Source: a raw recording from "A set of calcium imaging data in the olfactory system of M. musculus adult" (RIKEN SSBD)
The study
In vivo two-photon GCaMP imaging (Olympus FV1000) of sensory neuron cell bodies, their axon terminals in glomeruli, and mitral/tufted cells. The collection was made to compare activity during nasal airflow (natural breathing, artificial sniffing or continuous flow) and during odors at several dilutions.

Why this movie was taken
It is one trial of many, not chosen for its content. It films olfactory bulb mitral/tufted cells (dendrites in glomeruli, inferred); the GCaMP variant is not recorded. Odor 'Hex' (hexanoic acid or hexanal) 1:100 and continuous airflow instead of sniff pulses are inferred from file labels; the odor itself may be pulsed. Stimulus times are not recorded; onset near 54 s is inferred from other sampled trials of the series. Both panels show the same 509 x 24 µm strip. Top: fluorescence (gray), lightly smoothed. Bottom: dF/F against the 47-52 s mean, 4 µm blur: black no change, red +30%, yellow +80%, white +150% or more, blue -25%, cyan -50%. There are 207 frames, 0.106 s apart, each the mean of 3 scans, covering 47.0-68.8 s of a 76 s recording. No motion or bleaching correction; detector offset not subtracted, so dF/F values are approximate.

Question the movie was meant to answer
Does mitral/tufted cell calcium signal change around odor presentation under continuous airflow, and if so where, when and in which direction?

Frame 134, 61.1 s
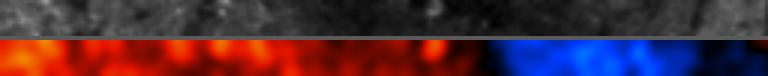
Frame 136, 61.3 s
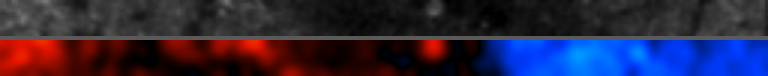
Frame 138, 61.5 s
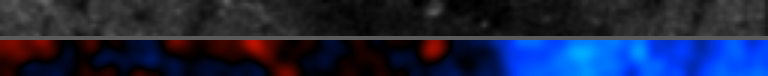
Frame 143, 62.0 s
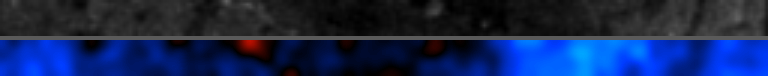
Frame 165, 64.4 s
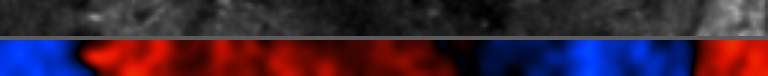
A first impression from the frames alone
Mitral/tufted calcium stays below resting level longer than the odor excitation lasted. Seen: GCaMP falls 25-35% below baseline within about 0.6 s of the last odor crest. The core is still about 20% down at the end, about 8 s later, while tissue across the cleft swings up to 30-50% above baseline. Known: a fall below baseline requires ongoing activity to be holding calcium up at rest. Inference: steady airflow may provide that drive, which is then withdrawn or opposed by interneuron inhibition. My earlier comparison found the undershoot in a second continuous-airflow trial and no comparable one in two periodic-airflow trials, so it may depend on airflow mode. No recovery of the core is seen, so it could also be a step to a new lower state, or a local focus change.

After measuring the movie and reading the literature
Brain calcium dips below rest after odor ends
After about six seconds of a strong odor, calcium in some patches of one mouse smell-centre strip falls well below its resting level and creeps back over many seconds, and which patches do so differs between steady and pulsed air through the nose.

What cannot be tested comes first: there is no airflow record, odor-free trial or calcium-insensitive channel, so cause is inferred. All four movies show one strip.

Seen: when odor ends under continuous airflow, a patch of olfactory-bulb neuropil falls from strong excitation to 36% below its resting fluorescence within about a second (baseline SD 4%). It is still 18% down 7.8 s later, after 6.2 s of excitation. This occurs in 2 of 2 continuous trials with nearly identical spatial profile (r = 0.985). Every core pixel takes part, in all thirds of the strip's height. Scan averaging and blur cannot produce it, although the excerpt hides full recovery and anything before 47 s that might have raised the baseline. The strip does not move sideways; a small focus change is not excluded.

The first reader was wrong on two points. The core recovers half its deficit with a time constant of 3-3.6 s, perhaps leaving a residue. And dips also occur under periodic airflow: 0 of 2 trials in the core, but 2 of 2 at the strip's edges, where the left reaches -43 to -45% and the right about -30%.

Dips are deeper where resting fluorescence is higher (4 of 4 movies) and smaller where the odor response is larger (4 of 4). The core rests 15-20% brighter under steady than pulsed air, the left edge about 30% dimmer. Fluctuation halves in the core during its dip; in periodic trials the left edge loses its 0.6 s rhythm while neighbours keep theirs. I infer that strong odor temporarily quiets cells, or their input, that were active at rest (about 75%). Reduced sensory input, inhibition and intrinsic afterhyperpolarization are not separable.

Against a simple 'lose the tone you had' rule: across airflow modes the change in dip follows the change in resting level over all bins (slope 1.0, r = 0.90), but that depends on the edges (r = 0.39 without them), reverses in the middle (r = -0.67), and dips are deeper under steady air even where resting level barely differs. A common floor holds only at the left edge. In continuous trials odor followed a 0.6 s clock, so delivery changed at odor-off; altered airflow is a live rival.

Nearest opened paper: PMC13116878, on airflow-supported resting activity of glomeruli. What remains is the relocation of post-odor dips with airflow mode, in one strip. The probable source, Iwata et al. 2017, could not be read and may plot these traces in Figure 8/S8. Post-odor suppression itself is a known kind of event.

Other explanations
Mechanisms within the 75%, untested: (a) reduced sensory input (receptor-neuron after-suppression), about 35%; (b) interneuron inhibition, about 28%; patches that dip and patches that do not lie side by side, which fits specificity but does not identify it; (c) intrinsic afterhyperpolarization or calcium-extrusion undershoot, about 12%; against: largest odor responders dip least (4 of 4 movies).
Outside it: (d) steady airflow changed or stopped at odor-off in the continuous trials, about 15%. Odor there followed a 0.6 s clock (1.67 Hz; trial-to-trial r = 0.90-0.93 during odor, -0.01 to -0.12 before, -0.11 to -0.19 after), so delivery changed at odor-off and the flow was not recorded. Against, only indirectly: in 2 of 2 periodic trials the left edge went quiet while neighbours still followed pulses. This is the rival that would make the airflow-mode difference trivial.
(e) Axial focus shift or blood-related darkening, about 7%: no lateral motion, and patches swap with airflow mode; but texture correlation drops, and there is no second channel.
(f) Lasting step to a new state, about 3%: partial recovery measured in 2 of 2; movie 34's core starts no lower (0.327 vs 0.312).

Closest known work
NEAREST OPENED: PMC13116878: awake mice, ratiometric sensor; glomeruli have stable, unequal resting activity, partly driven by airflow-evoked receptor-neuron firing, which permits graded decreases; also cites Iwata 2017 for airflow-responsive M/T dendrites in about 80% of glomeruli. Same: resting tone tied to airflow. Left as new: a post-odor dip whose location differs with airflow mode, in one strip.
PMC8059884 (opened): M/T suppression often with reduced glutamate; suppression scored only to 0.5 s after odor. PMC3027679 (opened): in rat, continuous airflow removes the slow rhythm and mitral cells fire continuously (cited from earlier work). PMC4585128 (opened): reduced M/T glomerular responses for minutes after 30 s odor; resting level not the measure. PMC3578271 (opened): juxtaglomerular INHIBITED and OFF cells; different cells. PMC7378796 (opened): sniff-locking. PMC3610170, PMC5719977, PMC8127944, PMC11908152 (opened): no matching dip in the passages found. PMC4463813, PMC8982644 (openings only): mitral afterhyperpolarization in slices. From memory, a lead only: post-burst silence after strong odor is classical electrophysiology.

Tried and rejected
Lateral drift (rejected). Whole-strip dimming or bleaching (rejected, x 200-440 near rest). Permanent step (disfavoured). 'No comparable undershoot in periodic airflow' (true for the core, false for the edges). One absolute floor for all patches (rejected beyond the left edge). Dip proportional to odor excitation (rejected, r = -0.40 to -0.61). Dip depth set wholly by airflow-dependent resting level, my own first reading (weakened: edges carry it, middle bins go the other way). Averaging or excerpting as cause: three-scan averaging, 4 um blur and gamma cannot make a seconds-long dip, and the unblurred-in-colour gray panel shows it in all thirds of strip height (movie 33: -0.28, -0.28, -0.24; 34: -0.28, -0.30, -0.29). The excerpt does hide the last 7 s of recovery and any earlier odor effects on the 47-52 s baseline. Trial-to-trial correlation in periodic movies is negative (-0.3 to -0.6), consistent with a phase offset between files; not used.

